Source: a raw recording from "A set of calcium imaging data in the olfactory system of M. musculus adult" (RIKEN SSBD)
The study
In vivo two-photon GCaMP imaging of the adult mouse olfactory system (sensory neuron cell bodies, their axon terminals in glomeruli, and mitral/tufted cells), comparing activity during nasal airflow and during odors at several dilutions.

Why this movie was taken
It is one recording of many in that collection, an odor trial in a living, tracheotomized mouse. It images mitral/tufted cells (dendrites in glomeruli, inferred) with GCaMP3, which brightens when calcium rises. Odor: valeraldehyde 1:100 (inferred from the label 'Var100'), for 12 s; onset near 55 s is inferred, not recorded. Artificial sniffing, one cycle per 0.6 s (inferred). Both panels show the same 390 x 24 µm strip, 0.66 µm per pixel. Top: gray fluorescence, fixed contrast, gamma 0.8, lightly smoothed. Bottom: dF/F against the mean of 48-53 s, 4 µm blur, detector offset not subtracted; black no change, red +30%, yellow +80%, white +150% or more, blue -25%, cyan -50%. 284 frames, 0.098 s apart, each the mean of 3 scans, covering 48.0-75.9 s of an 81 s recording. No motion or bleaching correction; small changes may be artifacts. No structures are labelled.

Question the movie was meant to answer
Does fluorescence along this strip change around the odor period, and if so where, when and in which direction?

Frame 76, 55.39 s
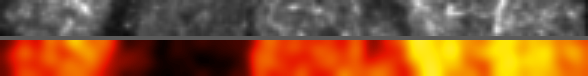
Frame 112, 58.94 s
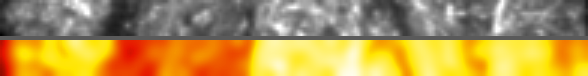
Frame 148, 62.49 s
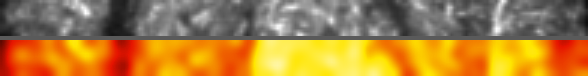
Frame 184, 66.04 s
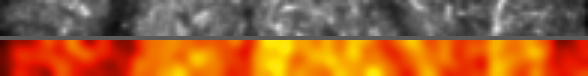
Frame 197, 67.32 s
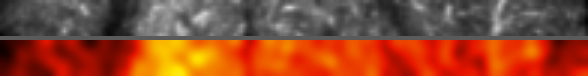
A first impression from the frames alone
The second territory is last to rise and peaks only after the others lose drive: release from inhibition or from an overly strong odor. Seen: it is near baseline at 55.39 s while its neighbors are up 35-80%. It then holds about 40-66% and climbs to about 75% by 67.7-67.9 s as the first and fourth collapse. Its smaller odor-period crests fall near its neighbors' troughs. Known: off responses occur in mouse glomeruli and have been attributed to release from inhibition. Inference: lateral inhibition may hold it down during odor. An untested alternative is a very sensitive receptor whose sensory neurons are partly silenced by high odor (depolarization block or strong presynaptic inhibition) and recover as concentration falls through their best range. The second idea predicts a stronger, earlier response at lower odor concentrations.

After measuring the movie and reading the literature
Late glomerulus peaks after the odor stops
In a mouse olfactory bulb, one patch (probably a glomerulus) starts responding to valeraldehyde about 0.2-0.4 s after most of its neighbors, stays at a moderate level during the odor, and steps up to its highest level as two of its three neighbors switch off, in 4 of 4 trials of one field; the cause is untested.

The cause of this response could not be tested: the movies offered hold no other dilution, no blank, no air-only switch and no sensory terminals. What follows concerns one glomerulus in four trials.

The observation holds. In a strip of four territories, probably glomeruli filled with mitral/tufted dendrites, the second (T2) is nearly silent at 55.39 s while its neighbors have risen (dF/F 0.07 against 0.82-1.55). It settles near 1.0, then reaches 1.48 at 67.66 s as the first and fourth fall. It peaks after odor end in 4 of 4 trials. The step exceeds every same-size fluctuation during odor in 4 of 4, and rising blocks lie only in T2 and its left edge. Drift is minute. Scan averaging and blur cannot make a seconds-long step. T2 is last to start in 4 of 4 by threshold, in 3 of 4 by half-rise.

The late start is mostly sniff timing. T2 crests about 160 degrees, or 0.27 s, after T4 in every trial, during odor and similarly afterward. The near-opposite rhythm needs no lateral inhibition.

The step is harder. Release from inhibition cannot be all of it, because T2, quiet before odor, stays raised for 6-8 s after T1 and T4 reach about baseline or below, so excitation must continue, perhaps from lingering odor (inference). Nor does the overshoot grow with T1 or T4; it shrinks from 0.38 to 0.17 as T4 grows, following T3 and T2's own size, though four ordered trials are weak evidence. Fits do not decide. Suppression proportional to T1 beats a simple drive in 4 of 4, but a separate offset transient with one more parameter beats it in 3 of 4, and a slow second rise beats it in 1 of 4. Holding-down during odor is therefore plausible, not shown.

An over-driven sensitive receptor would explain recovery on wash-out, but should respond early, and T2 is last. I put odor-period reduction of any cause at about even odds. Mitral/tufted signals cannot place it in bulb or sensory neurons.

The source paper could not be found. The nearest opened result is offset responses in 2% of responding mouse glomerular regions (PMC3578271). Glomeruli that respond less at high concentration (PMC11908152), prolonged glutamate drive (PMC8059884) and decrement-signaling cells (PMC6397952) are also known. What remains is a well-repeated combination in one glomerulus: a new case of a known kind. Dilutions and terminal imaging would decide.

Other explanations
1. Pure release from lateral inhibition by T1/T3/T4. For: the step coincides with T1/T4 falling. Against: persistence; across 4 trials the overshoot (0.38, 0.23, 0.19, 0.17) does not follow T1 (flat, 1.12-1.19) or T4 (rises, 1.27 to 1.90) but T3 (2.47, 1.91, 0.97, 0.98) and T2's own size. Weak: n=4, possible trial-order drift, T4's dF/F partly reflects its baseline, inhibitors outside the strip unseen. About 10% as whole story.

2. Very sensitive receptor over-driven by strong odor (block, saturation plus feed-forward or presynaptic inhibition). For: long after-response, rise on clearance. Against: it should fire earliest (expectation), yet T2 starts last in 4 of 4. About 20%.

3. A separate offset transient: true OFF drive, or airflow/valve disturbance. For: best fit in 3 of 4; T4 dips and rebounds near 68-70 s (a check plot). Against: no mechanism shown; the step is confined to T2. About 30%.

4. Slow arrival/departure of odor or slow build-up. For: late start, slow decay, best fit in 1 of 4. Against: early plateau, abrupt step. About 15%.

5. Motion, focus, display or averaging. Against: checks. Under 3%.

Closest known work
Nearest opened: PMC3578271 (passages): 2% of 91 responding mouse glomerular regions had OFF responses, and varying odor duration tied OFF cells to offset. Same: rise at odor offset in the glomerular layer. Differs: here an ON response plus overshoot in M/T GCaMP3, sniff-resolved, 12 s odor.

PMC11908152 (passages): nearly half of M/T glomeruli increase then decrease with concentration, linked to sensitivity and inhibition. Same: would predict larger response as odor weakens. Differs: separate concentrations; no offset overshoot in passages read.

PMC8059884 (passages): prolonged, facilitating and suppressive glutamate drive matching M/T calcium. Differs: no offset overshoot in passages read.

PMC6397952 (passages): some M/T cells signal concentration decrements. Differs: unit recordings, single-sniff steps.

PMC5890244 (passages): earlier responses expected for higher-affinity ligands. Differs: first-sniff spikes.

PMC6397951 (abstract only): glomerulus-specific onset latencies.

Left as new: only the combination in one glomerulus (late near-antiphase ON response, offset step, long after-response).

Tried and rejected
Rejected: display or color artefact (gray and color traces r = 1.00; same scale and mask); motion, focus, saturation, duplicate frames; ordinary fluctuation (4 of 4 above within-odor maximum); slow drive alone (worst fit in 4 of 4).
Not supported: overshoot scaling with T1/T4; the suppression model as the preferred fit (beaten by an offset transient in 3 of 4). My first draft treated the T1 fit as support for suppression; that is withdrawn.
Raw-data processing: 3-scan averaging (0.098 s) and 4 um blur cannot create a step lasting seconds, nor a 0.27 s lag. The 48-53 s baseline sets scale, not timing. The excerpt ends at 75.9 s, so full recovery is unseen.
Not runnable: dilutions, blanks, air-only switching, sensory terminals, pharmacology.

